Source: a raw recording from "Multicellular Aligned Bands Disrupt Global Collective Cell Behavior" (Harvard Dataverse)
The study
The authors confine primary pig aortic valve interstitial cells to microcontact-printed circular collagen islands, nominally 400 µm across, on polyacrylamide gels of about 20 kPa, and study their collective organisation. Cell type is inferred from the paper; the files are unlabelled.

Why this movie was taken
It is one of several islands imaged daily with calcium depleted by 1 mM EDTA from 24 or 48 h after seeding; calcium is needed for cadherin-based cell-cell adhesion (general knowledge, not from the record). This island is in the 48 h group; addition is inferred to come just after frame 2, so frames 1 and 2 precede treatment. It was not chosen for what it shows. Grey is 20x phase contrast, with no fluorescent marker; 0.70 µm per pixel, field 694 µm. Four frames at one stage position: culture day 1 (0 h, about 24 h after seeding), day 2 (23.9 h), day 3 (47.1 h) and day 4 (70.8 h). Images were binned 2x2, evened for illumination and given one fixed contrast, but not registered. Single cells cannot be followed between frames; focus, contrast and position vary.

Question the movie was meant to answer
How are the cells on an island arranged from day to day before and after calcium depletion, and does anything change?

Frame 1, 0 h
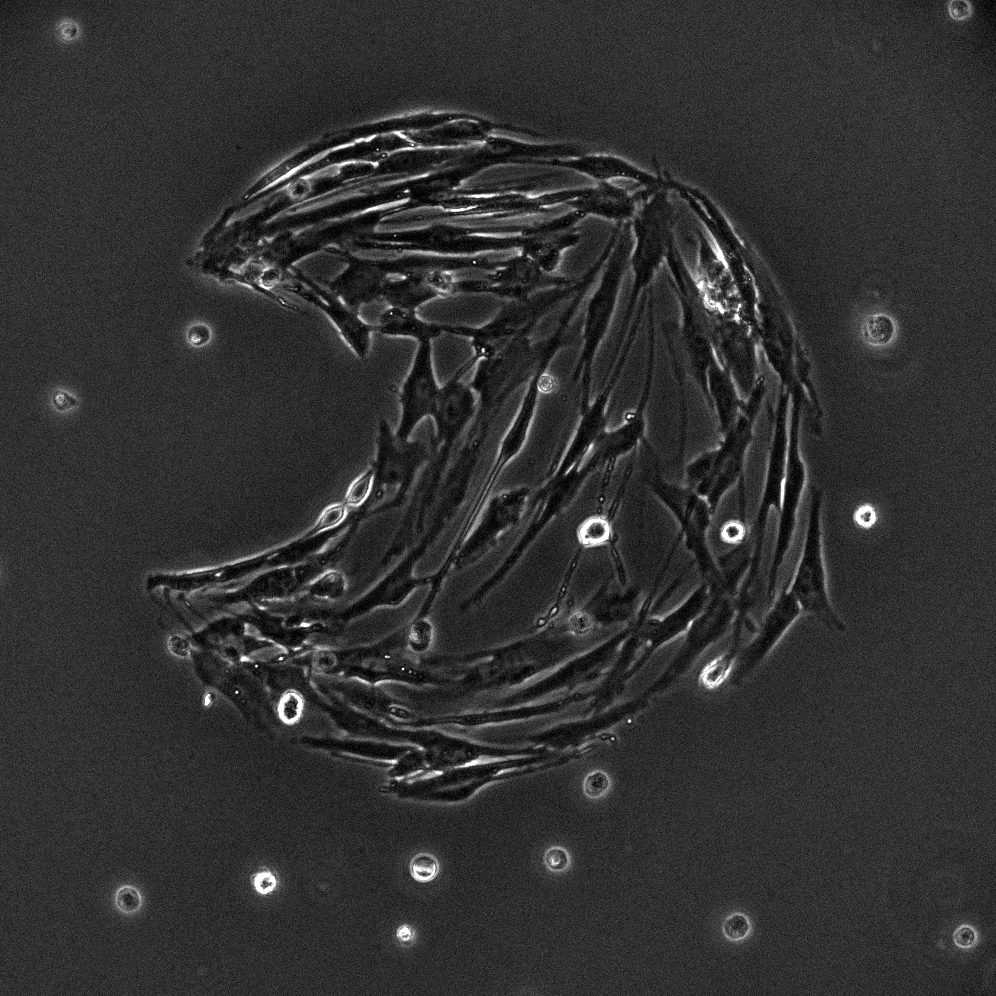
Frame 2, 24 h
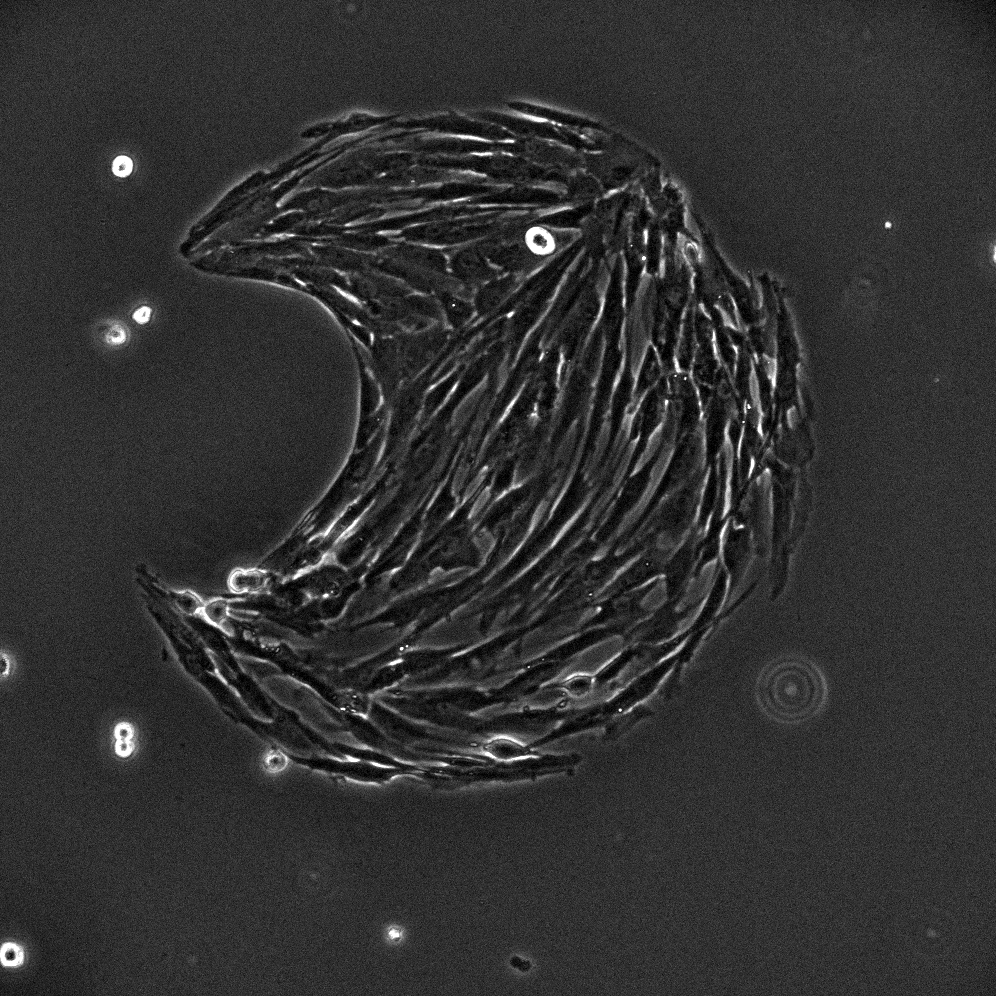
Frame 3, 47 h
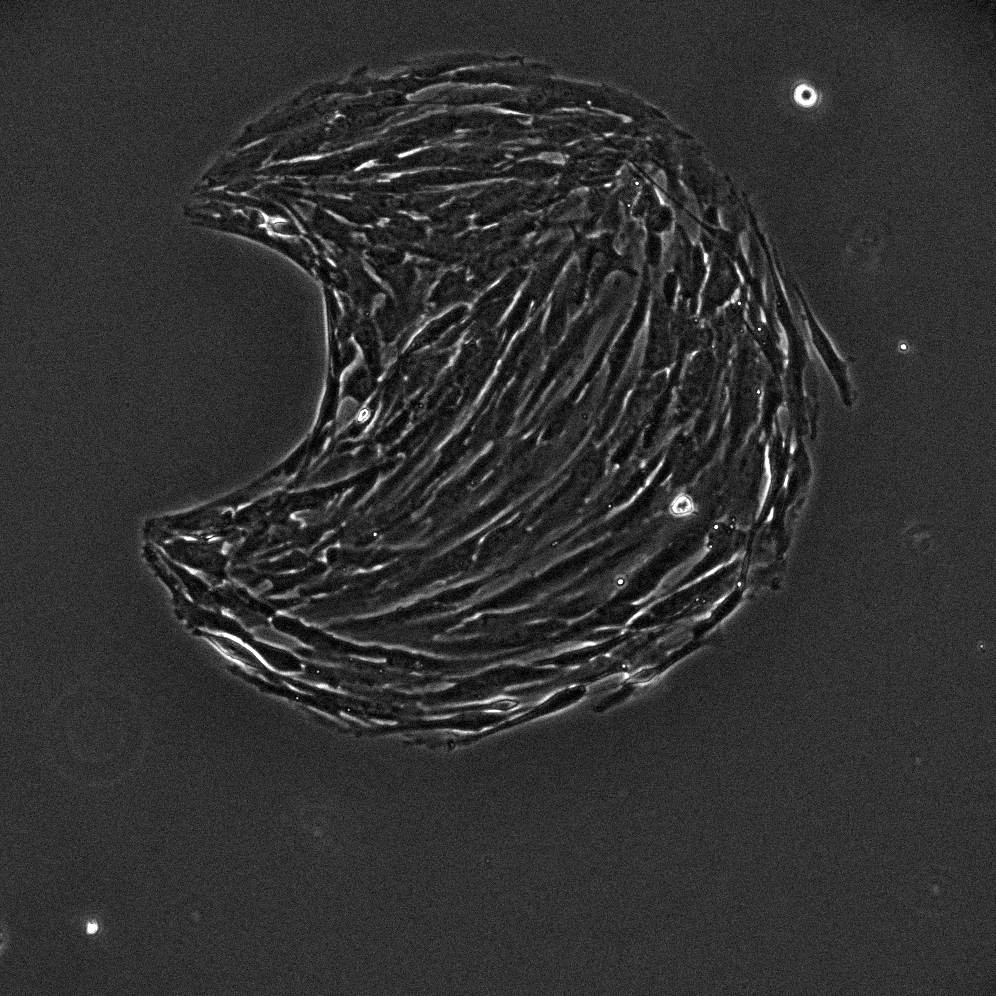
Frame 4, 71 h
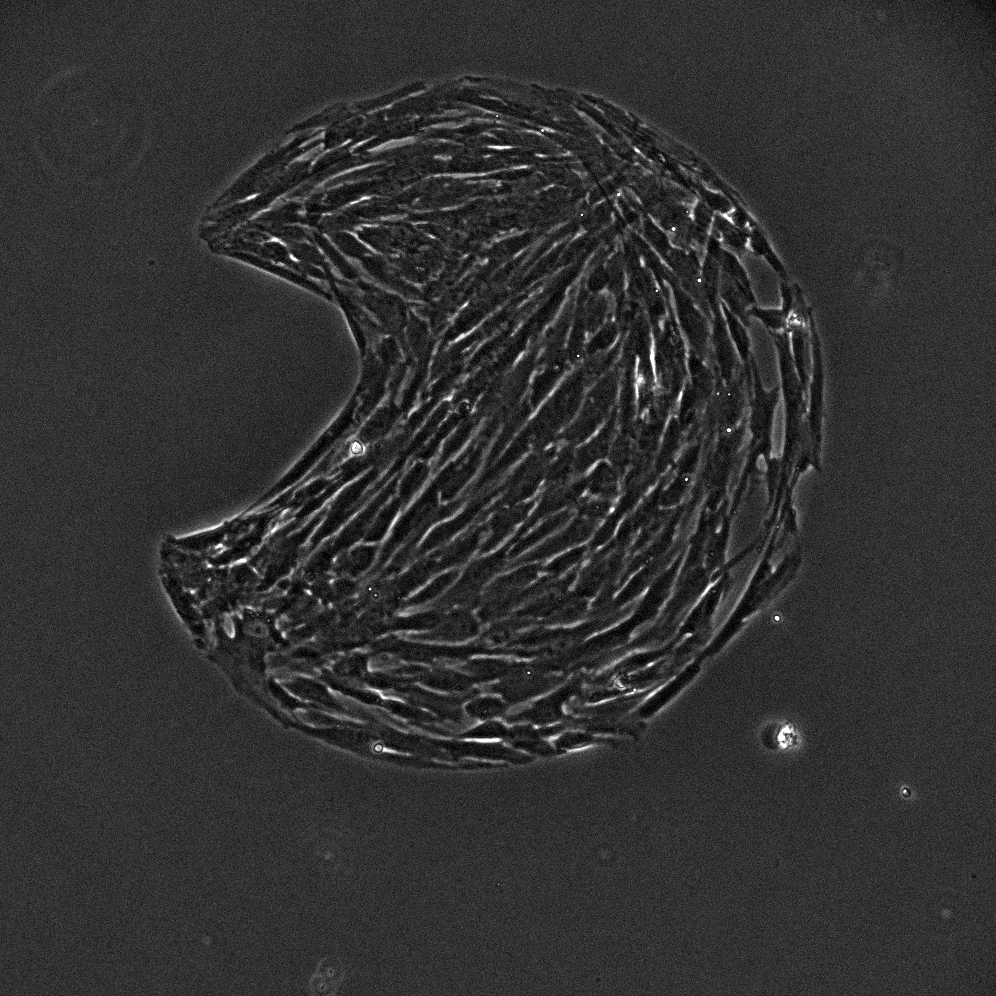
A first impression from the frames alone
The orientation junction persists and moves off the boundary after the inferred calcium depletion. Frames: at 0 h cells converge at or near the rim. At 71 h they converge inside it, with circumferential cells filling the space outside. Density rises greatly in between, yet the junction stays in the same sector. Inference: a boundary-attached defect has become an interior one, which may reflect inward motion, or addition of rim cells around a fixed matrix landmark. The second needs no defect movement.

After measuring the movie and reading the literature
Cell-alignment junction ends further from island edge
On one island of heart-valve cells, the point where differently oriented cells meet lay near the edge on day 2 and about 50 micrometres inside it on days 3 and 4, with cells lying along the edge outside it; two other crowded islands ended with similar depths, and nothing shows that removing calcium caused it.

What speaks against the finding comes first. No untreated island was available, so calcium depletion cannot be credited. The matrix staining that would separate a moving defect from rim cells added around a fixed landmark cannot be done on these files. Of five other movies opened, only one shows a similar shift, weakly.

Elongated cells confined to a disc tend to lie along its edge, and geometry then forces points where orientations cannot match. This island has one at upper right. Winding finds one +1/2 defect there in 4 of 4 frames, at 54-62 degrees. Its gap from the printed circle is 28 [25-32] um at 0 h, 13 [5-17] at 24 h, 49 [46-54] at 47 h and 55 [51-56] at 71 h. Registration on the notch tips agrees: slightly outward before treatment, then about 41 um inward by 71 h. Synthetic discs with known defects are recovered to about 7 um at depths of 20 um or more, and blanking the rim of late frames does not shift the core.

So the junction persists and ends deeper, but the first reader's wording needs narrowing. At 0 h a thin tangential layer already lay outside the core, and the sheet stopped short of its print. The clear boundary state is 24 h, and the clear step is 24-47 h. In that step the interior fan's aim point did not move (30 then 25 um); it moved only by 71 h (51 um). Rim filling may therefore account for the first step.

Other islands share an end point rather than a direction. In 3 of 3 crowded islands, 5 of 5 main defects end at 40-58 um. ROI18's two moved outward overall, B1_ROI1's upper one outward and its lower one inward from an open cleft. In the 24 h island ROI13 the gaps first grew, then fell to 26 and 51 um. This argues against EDTA setting a direction, without excluding a contribution: EGTA makes fibroblast rims circumferential.

Could the data format produce it? No projection or averaging in time was applied beyond 2x2 binning. But frames are a day apart, so defect identity is inferred, and phase contrast cannot separate overlapping layers; lines cross near the core at 47 and 71 h.

The best account, inferred, is ordinary edge alignment with a preferred defect depth. Crowding as driver is untested: cover is complete by 24 h and cells were not counted. Interior +1/2 defects of spindle cells in discs are known (PMC8767198). The source paper could not be opened. A new case of a known kind.

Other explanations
1. Rim cells added around a fixed landmark (about 0.25). For: from 24 to 47 h, when the core reading jumps, the fan's aim point stays (30 then 25 um) and rim order appears. Against: the core moves about 30 um relative to the notch tips in that interval, and the aim point moves in by 71 h. It may be right for the 24-47 h step. Matrix staining is the missing test.
2. Calcium depletion drives the shift (about 0.1). For: the step falls in the first treated interval; in 24 h ROI13 gaps also grew in its first treated interval (43 to 68 and 82 to 95 um); EGTA makes rat fibroblast rims circumferential. Against: ROI13 then reverses (68, 42, 26 and 95, 36, 51 um); ROI18 moves outward overall under EDTA (102, 51, 51 and 90, 104, 44 um); B1_ROI1's upper defect moves outward (89-112 to 43 um). Untreated islands are the missing test.
3. Registration, focus, smoothing or overlapping cell layers (about 0.1). Against: two registrations, five scales, synthetic recovery and rim blanking. For: overlap is not resolved in phase contrast, and dark lines cross near the core at 47 and 71 h.

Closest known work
PMC8767198 (opened) is the nearest: it reviews Duclos et al., where spindle cells in a disc hold two +1/2 defects at reproducible interior positions, equilibrium r/R 0.669. Same: disc, edge-parallel cells, interior +1/2 defects. Different: theory and other cells, no EDTA, no notch. Left as new: only the day-to-day depth of one such defect in valve cells on a notched island. Duclos et al. itself was not opened.
PMC8478414 (opened): EGTA makes patterned rat fibroblasts circumferential at the boundary. Same: calcium chelation and rim order. Different: starts from a radial rim; the passages read report no defect position.
PMC10019763 (opened): secreted matrix makes some +1/2 defects stationary and starts crisscross bilayers. Same: a defect that stays put; relates to the landmark and overlap rivals. Different: unconfined myoblasts.
PMC5789434 (abstract only): half-charge defects gather near the bounding surface; simulation.

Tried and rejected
Registration on the notch arc was dropped: fitted radius varies 115-142 px. Mask registration was only a rough check (IoU 0.90-0.95). The first circle fit of frame 1 touched stray cells and was redone on a cleaned mask, moving its gap by about 2 um. Defects in sparse early B1_ROI1 frames and in ROI17 vary with smoothing and were not interpreted. An extra +1/2, -1/2 pair near the lower tip of frame 4 and an extra boundary defect by ROI18's cell bridge were left out of the 5 main defects. Cover saturates at 24 h, so it cannot test crowding later.

